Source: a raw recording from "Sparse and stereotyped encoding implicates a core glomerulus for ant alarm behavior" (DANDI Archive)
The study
The authors image odour-evoked calcium in the antennal lobe of living clonal raider ants (Ooceraea biroi), giving alarm pheromones, general odorants or paraffin oil (negative control), and ask how alarm pheromones are represented across glomeruli and how alike this is between individuals.

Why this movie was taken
It is one of many recordings, from the unilateral alarm pheromone set; nobody chose it for what it shows, so it may be uneventful. A worker 91-98 days into adulthood (ObirOrco-QF2, 15xQUAS-GCaMP6s, ie1-DsRed) receives 3% 6-methyl-5-hepten-2-one from 2.3 to 7.3 s. GCaMP6s in olfactory sensory neuron axons brightens as calcium rises. Right antennal lobe; up is lateral, right is anterior, though the picture may be rotated or mirrored. Two-photon, 40 volumes, about 1.2 s apart, 0 to 47.18 s; 0.385 µm per pixel. Left: fluorescence, maximum projection of 8 of 33 planes (35-140 µm deep, 15 µm apart), dim planes brightened. Right: largest dF/F among the planes against the first two volumes, black 0% or less, white +188%; falls are not shown. Depth is lost. Sideways shifts were cancelled per plane, but drift in depth and bleaching were not corrected; movement can cause speckle, patches or bright edges.

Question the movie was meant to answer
Does fluorescence in the antennal lobe change around the odour, and if so where and when?

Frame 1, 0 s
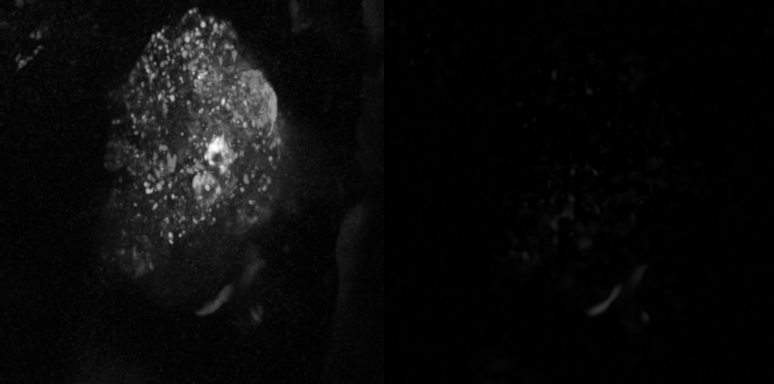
The antennal lobe, the ant's first olfactory relay, is at rest before the odour, its sensory axon terminals holding baseline calcium. Olfactory sensory neurons send axons here from the antenna. In insects generally, neurons sharing a receptor converge on the same glomerulus, where they synapse onto projection neurons and local interneurons; ants have expanded this plan to hundreds of glomeruli. Here the Orco driver puts GCaMP6s in the sensory neurons, so the signal reports input to the lobe rather than the output of projection neurons. When odour drives these neurons to spike, calcium enters their terminals, triggers transmitter release and brightens GCaMP6s.

Resting fluorescence already outlines the lobe: a larger, smooth glomerulus sits at its probable anterior edge, brighter ring-like neuropil lies near the centre, and many small puncta are probably axon varicosities or reporter aggregates. Brightness here mixes reporter amount with calcium, so bright glomeruli need not be active.

The dF/F map is nearly black, as it must be, since this volume is half of its own baseline. The faint curved streak outside the main glomerular mass is more likely tissue movement than calcium. From 2.3 s, the alarm-type ketone will test whether a few glomeruli or many receive active input.

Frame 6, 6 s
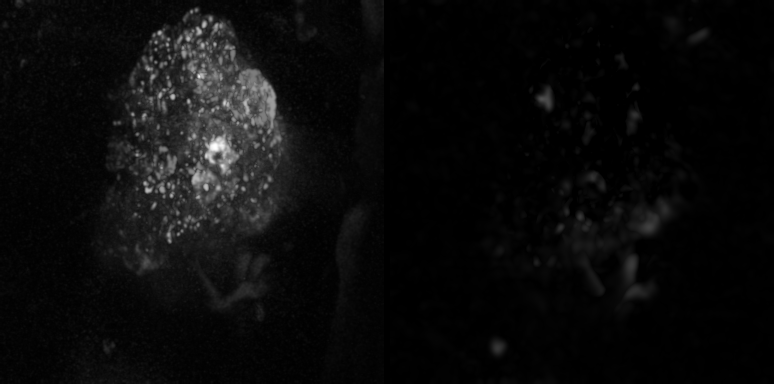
A small group of sensory axon terminals has probably begun responding to the ketone, while most of the lobe stays near baseline. One compact patch on the probable posterior-lateral side of the lobe is absent at 4 s, clear at 5 s (dF/F about 28%) and stronger at 6 s (about 44%), with the odour still on. It holds its place and is only 5–6 µm across, as expected if calcium is building in one glomerulus or part of one. In two other recordings from this ant, one with the same ketone and one with 4-methyl-3-heptanone, almost the same spot lights up in the same volume, which makes a chance event unlikely. The lag after 2.3 s could combine odour delivery, spike-driven calcium entry and the slow rise of GCaMP6s.

Two other signals are less certain. A cluster at the medial edge is as bright as the patch at 5 s, but it begins while the neighbouring tissue shifts and breaks up by 6 s. A broader patch at the probable anterior-medial margin shows at 4 s, fades at 5 s and returns at 6 s, beside the same moving tissue. The streaks outside the lobe already shifted at 1 s, before odour, and arcs across the lobe at 2 s vanish by the next volume, so both are better explained by movement. The large anterior glomerulus shows no clear, sustained rise, which so far argues against lobe-wide activation.

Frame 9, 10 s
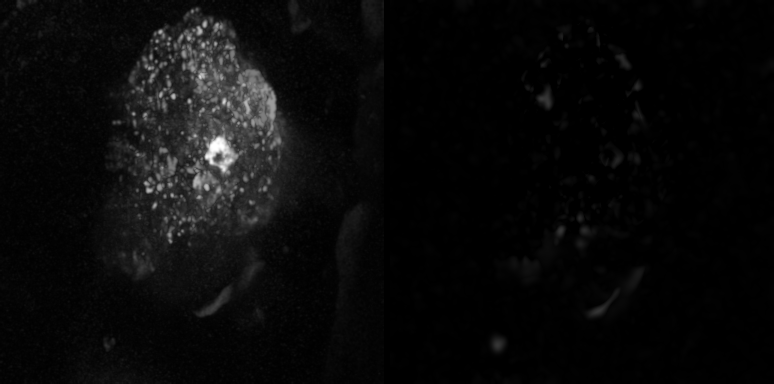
The posterior-lateral terminals have passed their peak and are probably clearing calcium after the odour ended at 7.3 s. Their dF/F holds near 45% from 6 to 8 s, then falls by about a third to 31% at 10 s, in either position of the moving tissue. Lingering odour, continued firing or GCaMP6s decay could set this slow fall, with depth drift adding to it.

The doubtful anterior-medial patch now looks more like a glomerulus: at 7 s it is compact and rounded with a dimmer centre, it weakens at 8 s and is essentially gone by 10 s. Tissue outside the lobe flips between positions and sits in similar ones at 7 and 10 s, so the loss is hard to blame on that movement alone. Falling spike input and calcium clearance would explain it.

At 8 s a bright strip flashes along the edge of the large anterior glomerulus while its interior stays dark, and it is largely gone at 10 s. Calcium should not fill only an edge and vanish so fast, so the brain probably gave a brief jolt about 1 s after the odour.

A faint ring of dF/F (about 13%) first appears at 10 s on the anterior-medial side of the bright central ring, whose fluorescence also rises. This is only 2–3 s after odour offset, so a late response is possible but unproven. Most of the lobe stays near baseline.

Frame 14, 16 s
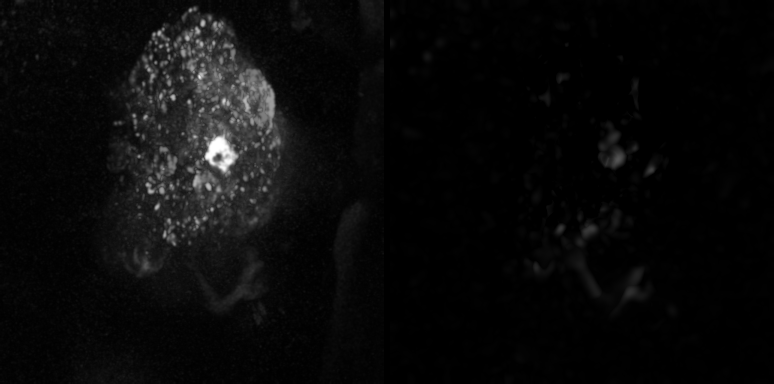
Sensory terminals in the central ring may be gaining calcium late, although slow depth drift could also explain the change. The ring's anterior-medial part, a faint outline at 10 s, climbs steadily from about 13% to 42% dF/F by 16 s. A smaller rounded lobe joins it on the lateral side by 13 s, and both persist through the tissue's repeated shifts. That persistence argues against flicker, and bleaching would dim the ring rather than brighten it. The rise begins 2–3 s after the odour ends but is still growing 8 s after, longer than GCaMP6s kinetics alone would explain. Prolonged firing could cause it; simple lingering odour fits less easily, because the posterior-lateral terminals are dimming at the same time. Very bright neuropil sliding further into an imaged plane is the main alternative. Small spots beside the ring strengthen over the same period, as drift might also produce.

The posterior-lateral patch fades gradually to about 9% by 16 s, consistent with terminals clearing calcium. The anterior-medial signal returns at 11–12 s without odour and fades again beside the moving tissue, so my earlier reading of its loss as response offset now looks weaker.

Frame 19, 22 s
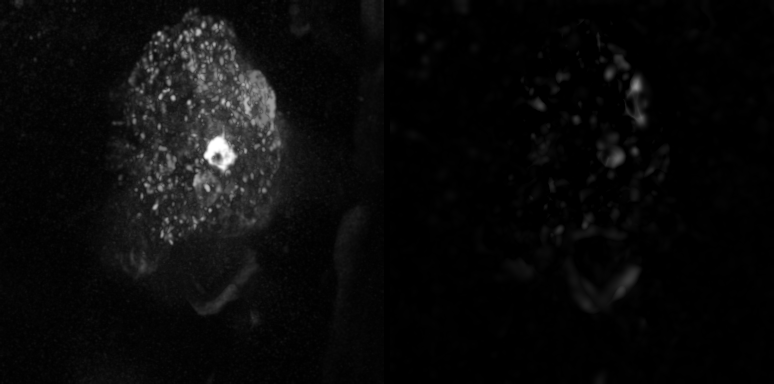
Movement of the brain, rather than new sensory input, probably dominates this interval. The anterior-medial patch is broad at 17 and 19 s, weaker at 18 s and nearly absent at 16 and 21 s. Small medial spots do roughly the reverse, and tissue outside the lobe shifts alongside both. Terminal calcium is unlikely to rise and clear in step with these shifts, so the patch's earlier rise and fall is no longer good evidence of odour onset and offset.

The anterior-medial part of the central ring stays at about 41–49% dF/F throughout, but its lateral neighbour is fuller at 17–19 s and weaker by 21–22 s. Sustained terminal calcium therefore remains possible in the first, while changing depth explains the second more simply.

At 22 s, speckle appears across the lobe and bright patches line the large anterior glomerulus's edge, while its interior does not brighten uniformly. That pattern suggests a jolt, stronger than the one at 8 s, not lobe-wide firing. The posterior-lateral patch is faint at 17 s, flickers back at 18 s and is gone at 19–21 s, so the last of its signal also depends on position. Its earlier smooth rise and fall through several positions remains the most credible response.

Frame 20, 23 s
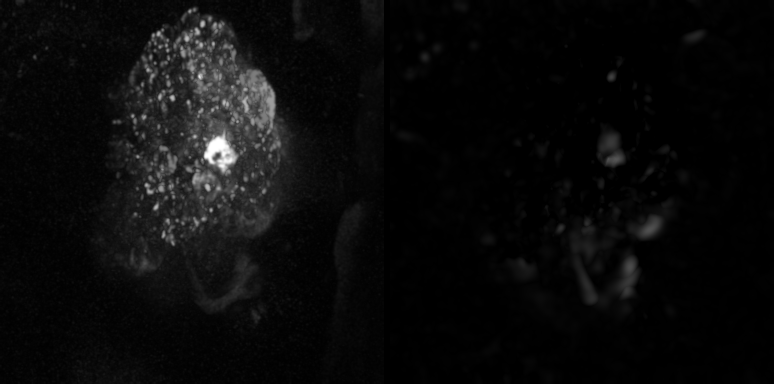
The brain has probably settled back from the 22 s jolt, with no sign of a new wave of sensory input. The speckle across the lobe and the bright edge of the large anterior glomerulus disappear within one volume, about 1.2 s. GCaMP6s usually decays more gradually, and calcium would not be expected to trace only that glomerulus's edge, so this supports movement over firing.

As those signals vanish, the anterior-medial patch returns as a compact curved spot, the tissue medial to the lobe shifts, and the central ring's lateral neighbour becomes fuller. That neighbour was also full at 17–19 s, when the patch was mostly present, and weak at 21–22 s, when it was nearly absent. This shared switching, about 16 s after the odour ended, suggests that brain position sets much of both signals. The ring itself stays elevated in both positions, so sustained calcium or slow depth drift remains possible there. No distinct posterior-lateral patch remains.

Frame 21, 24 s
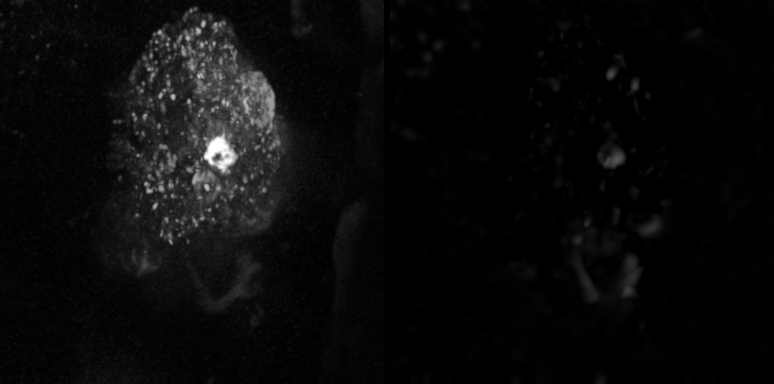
The brain probably shifts slightly again, and the sensory terminals give no sign of a fresh response about 17 s after the odour ended. In one volume the central ring's lateral neighbour fades to a faint wisp, while the ring's own dF/F spreads from its medial-anterior part around more of its rim. The anterior-medial patch dims but keeps its curved shape, and small spots in the lateral part of the lobe brighten.

Lateral neighbour and anterior-medial patch weaken together, which extends their shared switching, although the patch is not lost this time. A small change in depth could swap which part of the very bright ring neuropil lies in an imaged plane, whereas independent sets of axons would have to gain and lose calcium in step. The ring's elevation therefore persists, but its internal pattern also depends on position, which makes it weaker evidence for sustained calcium than I suggested at 23 s. The large anterior glomerulus remains near baseline.

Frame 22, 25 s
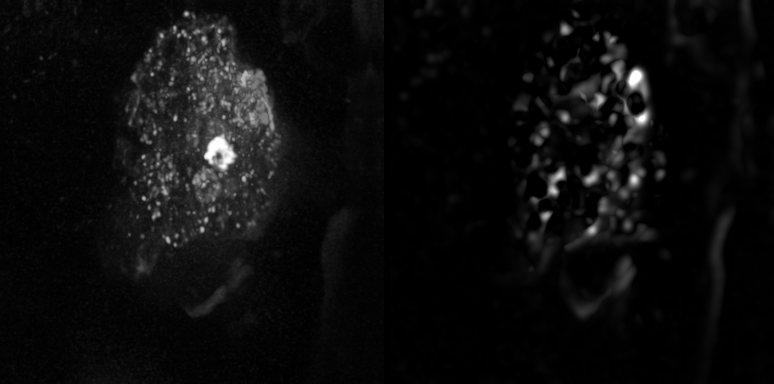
The brain probably jolts again, more strongly than at 22 s, so this sudden change is unlikely to be a burst of sensory input. Within one volume, speckle fills the lobe and two very bright patches cap the large anterior glomerulus, joined by a rim around an interior that stays near or below baseline. Calcium entering that glomerulus's terminals should brighten its neuropil more evenly. Structures beyond the lobe, including a long strip anterior to it, change in the same volume, and the V-shaped tissue on the medial side is reduced to a single streak, which points to the whole preparation moving, probably in depth.

The central ring remains bright in fluorescence. Its dF/F loses its rounded outline among the speckle, but the level on its anterior-medial side, about 46%, is the same as at 24 s. Because speckle elsewhere is now nearly as strong, this volume cannot show whether the ring's own elevation survives the jolt. A small calcium change anywhere could be hidden.

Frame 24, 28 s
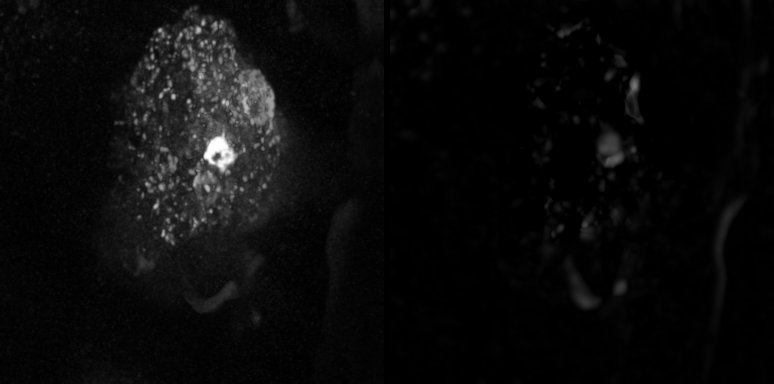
The brain probably stays displaced through 27 s and then returns part of the way by 28 s, with no sign of a new odour response. Almost the same speckle and bright caps on the large anterior glomerulus persist from 25 to 27 s, so this was a held shift rather than the momentary jolt I described. By 28 s the speckle has collapsed and only a thin trace of the glomerulus's edge remains, while its fluorescence regains a rounder outline. Calcium clearing from terminals should leave a dimmer version of the same pattern, whereas here the pattern is replaced within one volume. The long strip anterior to the lobe is still as bright as during the displacement, so the return is incomplete.

As the brain resettles, the central ring's rounded dF/F becomes distinct again, with a full lateral neighbour. The ring's anterior-medial side measures about the same, near 45%, before, during and after the shift, which lasting terminal calcium or a lasting depth offset could both produce; the neighbour follows position. The anterior-medial patch is not distinct this time, so its switching with that neighbour is looser than I suggested.

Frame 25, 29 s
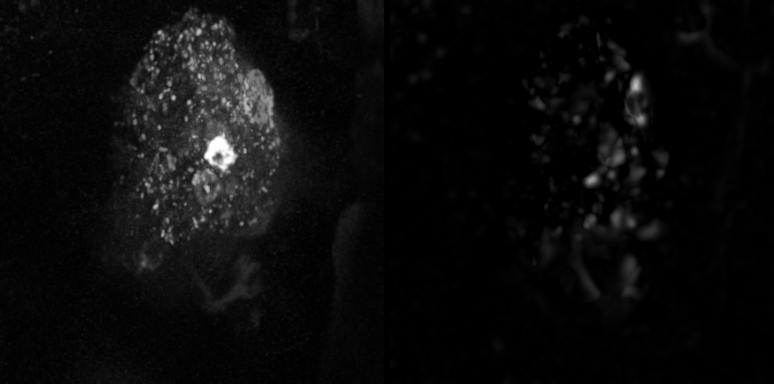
The brain probably shifts again, so its resettling at 28 s lasted about one volume, and these sensory terminals still give no convincing late response some 22 s after the odour ended. The large anterior glomerulus regains bright caps at both ends around an interior that stays near baseline, while its fluorescence outline narrows. That pattern resembles 25–27 s but with less speckle, suggesting a smaller displacement. Outside the lobe, the long anterior strip fades from the dF/F map, a branched structure, possibly a trachea, appears, and the V-shaped medial tissue changes form, all within the same volume.

The central ring's lateral neighbour breaks into weaker fragments just as a compact spot brightens medial to the ring and several patches appear along the anterior-medial margin. Separate axon groups could fire at this moment, but a new depth of section explains the exchange more simply. Margin patches now rise as the neighbour weakens, so the shared switching I proposed at 23 s no longer holds.

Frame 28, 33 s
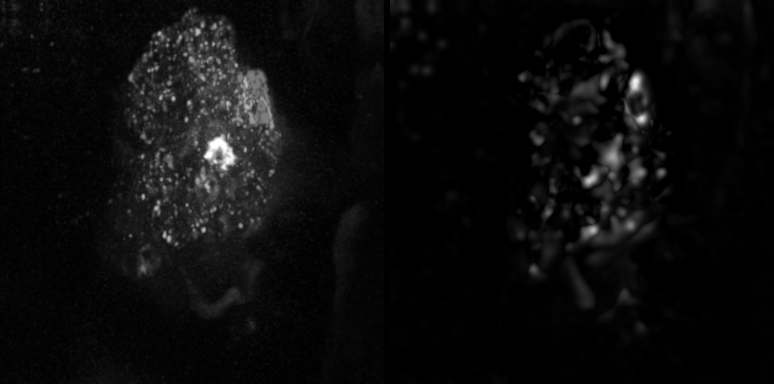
The brain probably holds the displaced position it reached at 29 s through 31 s, then jolts further by 33 s. I see no convincing odour response in the sensory terminals about 25 s after the stimulus ended. The large anterior glomerulus keeps its bright caps and dark interior in every volume, even at 30–31 s when the rest of the lobe is fairly quiet. Caps and lobe-wide speckle can therefore occur separately, perhaps because a lasting depth offset produces the caps and larger jolts add the speckle.

At 33 s patches spread across the lobe within one volume, the central ring's dF/F turns from rounded to star-shaped, and the glomerulus's fluorescence becomes straighter-edged, while the V-shaped medial tissue also changes form. The ring's dF/F jumps from about 50% to 82% just as its projected fluorescence falls by about a tenth, which suits a new section through it better than calcium entry. Simultaneous firing of many axon groups would not reshape these structures. A faint, ring-like patch at 30–31 s overlaps the site of the odour-time posterior-lateral patch. It is broader and weaker than that compact patch was, and it breaks up at 33 s, so renewed activity there is unproven.

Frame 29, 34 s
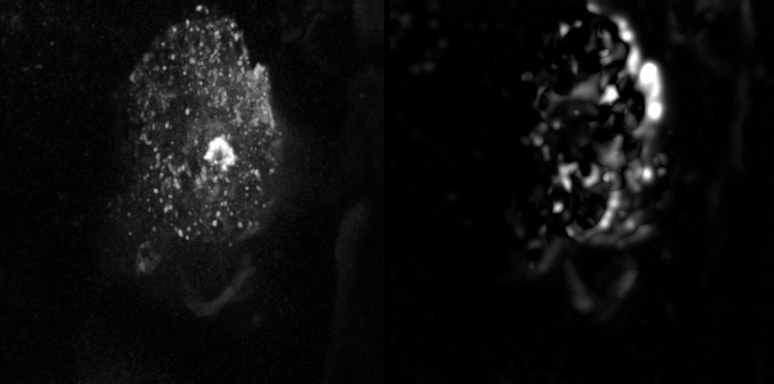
The brain probably lurches further, and the sensory terminals show no credible new odour response about 27 s after the stimulus ended. Within one volume the two caps on the large anterior glomerulus merge into an intense band along its outer side, which continues along the lobe's anterior-lateral border, while the rest of the glomerulus is dark or patchy. Active axons would brighten neuropil within glomeruli, whereas a lobe edge sliding or tilting into formerly dim space would give this one-sided rim. The glomerulus also loses its smooth texture in fluorescence, as if another part of it now lies in the imaged planes.

The V-shaped medial tissue regains both arms in the same volume, supporting movement. Depth offset alone, my explanation for the caps at 33 s, may be too simple; residual sideways shift or tilt probably contributes. The central ring's star-shaped dF/F stays similar or slightly weaker, giving no sign of further calcium entry there.

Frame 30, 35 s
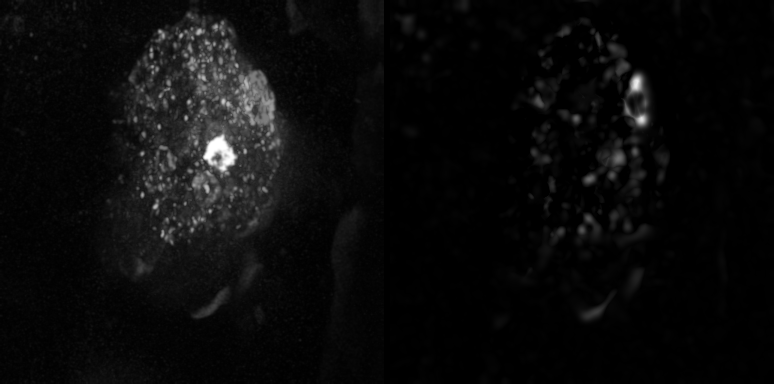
The brain probably swings part of the way back from its 34 s lurch, and the sensory terminals still show no credible odour response about 28 s after the stimulus ended. Within one volume the intense band along the lobe's anterior-lateral border vanishes and the lobe-wide patches shrink to faint speckle. Terminals that were truly that active would probably leave a fading copy of the same pattern through slow calcium clearance and GCaMP6s decay, but here a different pattern replaces it.

The large anterior glomerulus regains its rounded, textured fluorescence and its two caps around a dark interior, much as at 29–31 s. This partial return suggests that the larger displacement relaxed while a smaller offset remains. The V-shaped medial tissue breaks into separate streaks, so the section has not returned fully.

The central ring looks fuller in fluorescence, and its dF/F changes from star-shaped back to a rounded patch at about 50%, its level at 30–31 s. The extra signal during the lurch therefore followed position, while the elevation beneath it came back unchanged. That leaves sustained calcium or a lasting depth offset, and this volume does not separate them.

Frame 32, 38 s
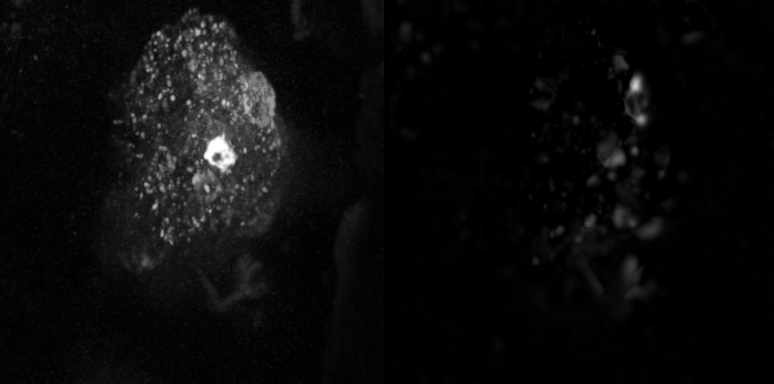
The brain probably holds still through 36 s and then shifts again by 38 s, leaving no convincing odour response in the sensory terminals about 30 s after the stimulus ended. Two smooth, glomerulus-sized patches appear at the anterior-medial margin within one volume. They could be axon terminals gaining calcium spontaneously, but the medial tissue turns from an oblique streak into a branched form in the same volume. Margin patches and that form also appeared together at 29 s, so a recurring brain position that brings different neuropil into the imaged planes explains both more simply.

Much of the fine speckle fades, while the large anterior glomerulus keeps its two caps, slightly dimmer, around a dark interior. This again suggests a lasting offset beneath the shorter shifts. The central ring's dF/F holds at about 50%, as in the previous quiet volumes, and its lateral neighbour becomes somewhat fuller, which does not separate calcium from depth drift. At the posterior-lateral site a faint ring-like signal remains at 36 s and dims by 38 s. It resembles the one at 30–31 s rather than the compact patch seen during odour, so position again explains it better than a returning response.

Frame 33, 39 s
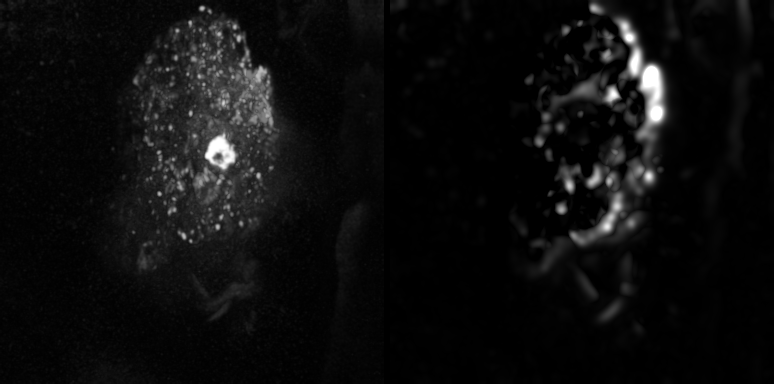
The brain probably lurches again, almost exactly as at 34 s, and the sensory terminals show no credible odour response about 31 s after the stimulus ended. Within one volume an intense rim forms along the lobe's anterior-lateral border and the outer side of the large anterior glomerulus, and a broken one follows the anterior-medial margin. Axon groups in many glomeruli would have to fire together, only at the edge, and in the same pattern as 5 s earlier, to draw this.

The glomerulus's fluorescence turns ragged, while the lobe's overall outline changes little. A wider section of the lobe sliding into planes that previously cut it narrower could explain both, which favours depth shift or tilt over sideways movement. The medial tissue also rearranges.

The two smooth anterior-medial patches from 38 s are replaced by this rim, giving no sign of calcium decaying in place. The central ring stays bright in fluorescence, and its anterior-medial dF/F, about 45%, is only slightly lower than at 38 s. It merely stops standing out, because the surrounding speckle is now as strong, and its lateral neighbour loses its rounded form, so this volume neither supports nor weakens sustained calcium there.

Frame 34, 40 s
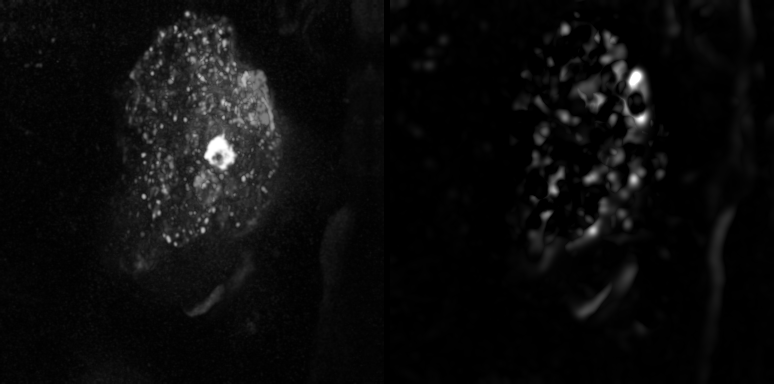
The brain probably swings back from its 39 s lurch into a position it has held before, and the sensory terminals give no credible odour response about 33 s after the stimulus ended. Within one volume the intense rim along the lobe's anterior-lateral border disappears, while the large anterior glomerulus regains its rounded, textured fluorescence and its two caps around a dark interior. Calcium clearing from terminals would not restore that shape.

Speckle spreads through the lobe, the medial tissue becomes a single oblique streak, and the long strip anterior to the lobe stands out again. The lobe's pattern is almost a copy of 25–27 s, so the brain seems to revisit a few positions rather than only drift one way. Body or mouthpart muscles, or haemolymph pumping, could drive this, but none is visible here.

The central ring's anterior-medial side keeps about 40% dF/F, close to the 43–46% it had in this same position at 25–27 s. Comparing like positions in this way gives no sign of a large change since then, so a sustained calcium rise or a sustained depth offset both remain possible.

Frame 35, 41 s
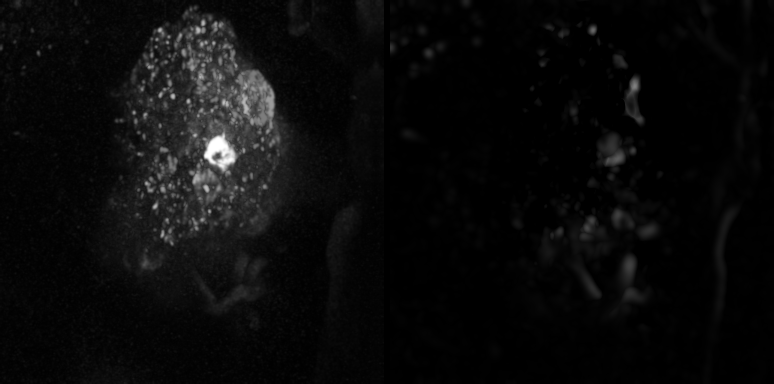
The brain probably swings back towards its resting position, and the sensory terminals show no convincing odour response about 34 s after the stimulus ended. Within one volume the lobe-wide speckle nearly vanishes, and the large anterior glomerulus loses its bright caps, keeping only a thin outline along its posterior side while its fluorescence becomes rounder and smoother. Calcium cleared from terminals would not reshape a glomerulus. Near loss of the caps also means the offset I called lasting at 35 and 38 s is largely reversible, although the long anterior strip still shows, so the return is not complete.

The branched medial tissue returns together with smooth patches at the anterior-medial margin, as at 29 and 38 s, so those patches again follow brain position better than odour timing. One small punctum at the lobe's lateral tip also brightens in this volume; one axon varicosity could be active, but a bright punctum entering an imaged plane is as likely.

The central ring's dF/F regains a rounded lateral neighbour and a slightly brighter medial-anterior part, much as at 28 s, another partial return. This is compatible with modest sustained calcium, but a small residual depth difference in such bright neuropil could produce it too.

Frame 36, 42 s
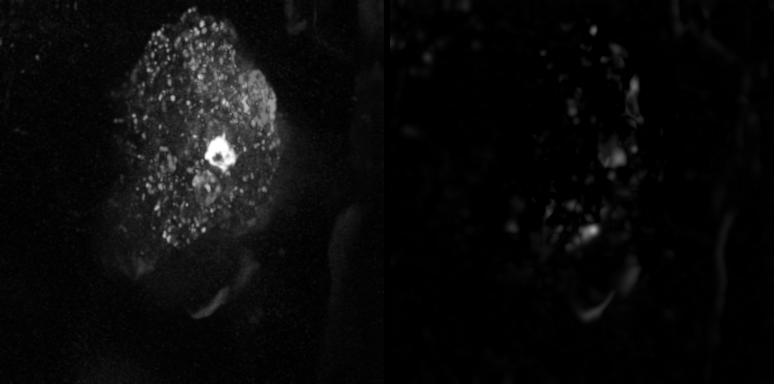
The brain probably makes another small shift from its near-resting position, and the sensory terminals still show no convincing odour response about 35 s after the stimulus ended. A compact spot at the lobe's medial edge brightens within one volume to become the strongest signal inside the lobe. Axon terminals there could be firing spontaneously, but the smooth anterior-medial patches vanish and the branched medial tissue becomes a curved streak in the same volume. Medial spots and the anterior-medial patch also alternated at 16–22 s, so a change in which neuropil lies in the imaged planes explains the exchange more simply.

The large anterior glomerulus keeps only a thin, dim edge signal and no bright caps, so this shift is milder than the lurches at 34 and 39 s. The central ring's lateral neighbour fades as the ring's medial-anterior part broadens and brightens, an exchange much like that at 24 s. Modest calcium in the ring remains possible, but its pattern again changes with position.

